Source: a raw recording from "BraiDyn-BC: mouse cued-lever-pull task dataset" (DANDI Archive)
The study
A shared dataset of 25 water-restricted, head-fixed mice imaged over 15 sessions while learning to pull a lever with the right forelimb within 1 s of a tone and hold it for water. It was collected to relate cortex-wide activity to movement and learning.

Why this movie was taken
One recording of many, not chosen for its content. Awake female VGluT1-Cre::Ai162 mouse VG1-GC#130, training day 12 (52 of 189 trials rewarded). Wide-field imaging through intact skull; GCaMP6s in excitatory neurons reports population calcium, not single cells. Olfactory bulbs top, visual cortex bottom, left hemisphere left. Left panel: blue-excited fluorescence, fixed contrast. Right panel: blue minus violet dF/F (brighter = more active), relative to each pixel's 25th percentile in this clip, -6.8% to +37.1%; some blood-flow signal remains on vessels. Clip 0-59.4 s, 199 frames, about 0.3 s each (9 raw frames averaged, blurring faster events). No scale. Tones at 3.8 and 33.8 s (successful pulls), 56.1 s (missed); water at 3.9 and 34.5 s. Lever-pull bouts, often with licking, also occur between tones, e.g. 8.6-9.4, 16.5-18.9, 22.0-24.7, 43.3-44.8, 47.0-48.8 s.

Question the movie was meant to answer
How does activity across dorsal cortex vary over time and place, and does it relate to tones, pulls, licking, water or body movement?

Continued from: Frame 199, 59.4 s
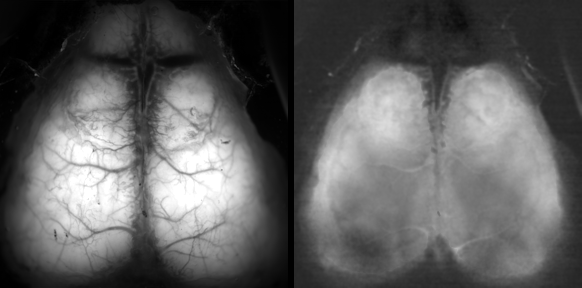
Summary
Excitatory neurons of dorsal cortex, linked through thalamic, callosal and recurrent connections, moved through a few recurring states. In a frontal-lateral state, GCaMP6s signal rose in both frontal motor areas and along the lateral margins while central somatosensory cortex lagged. Its abrupt bursts began at 3.6, 14.1, 16.5, 21.6, 33.9, 39.6, 46.8 and 59.1 s, and most waned within about a second even when pulling continued.

In a limb state, probable forelimb and hindlimb-trunk cortex were active bilaterally for one to several seconds (4.5-8.1, 17.7-18.9, 34.8-37.8, 47.7-49.5 s), strongest at 35.7 s, probably through paw, postural and licking feedback. Quiet phases followed, with suppression (15.3, 42.0, 58.5 s; almost global at 42.0 s) or visual dominance (13.8, 20.7, 46.5 s). Frontal activity often preceded the limb state, but the cycle was not fixed. The olfactory bulbs followed the limb state by about 0.3-0.6 s.

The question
Activity clearly varies over fractions of a second to seconds, and by region (16.5, 35.4, 46.5 s). Its clearest relation is to movement. All eight abrupt frontal bursts began in the same frame as a recorded pull onset or up to about 0.6 s before one. About half the pull onsets lacked one (8.6, 12.2, 26.5, 43.3, 51.7 s). Limb activity tracked the body-movement sensor over 2 s periods (correlation about 0.75-0.8), as it did in five other recordings of this task, including two of this mouse; frontal activity did not track it here. A pull without licking (14.3 s) brought a frontal burst, and licking without a pull (54.9 s) a milder frontal-lateral then limb sequence, so neither action alone explains the pattern.

At 33.8 s the tone was followed within 0.4 s by frontal activity, before the pull, lick and water at 34.5 s; this is a cue response or preparation, not reward. At the missed tone (56.1 s) frontal cortex stayed flat. At 3.8 s tone, pull and licking coincided. With three tones this is suggestive only, and no effect of water itself can be isolated. Bilateral limb activity argues against a purely right-forelimb response.

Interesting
1. Frontal-lateral bursts rise within one or two frames and mark pull onset rather than duration (14.1, 16.5, 39.6 s), sometimes leading it (21.6, 33.9, 59.1 s). They could be motor commands or arousal at movement onset. Abnormal discharge reported in some GCaMP6 lines (PMC5604087) is less likely, because none came without a pull close by. I am confident of the timing but not the cause. Raw-rate imaging with body video, pupil tracking and electrical recording would help separate these.

2. The visual cortices become active unequally, and the favoured side changes: right at 13.8, 39.6 and 46.5 s, left at 20.7 and 39.3 s. Callosal coupling evidently does not enforce symmetry. Several visual rises came just before a pull (13.8, 46.5, 58.8 s), so an internal state change is possible, as is eye movement or one-sided visual input. I am confident of the asymmetry and unsure of its source. Eye tracking and recordings in darkness would test this.

3. The olfactory bulbs stay out of frontal surges, then brighten as limb activity develops (17.7, 41.1, 47.7 s). This could reflect movement-linked sniffing. I am moderately sure of the timing, but blood flow may contribute. A nasal airflow sensor and comparison with the violet channel would test it.

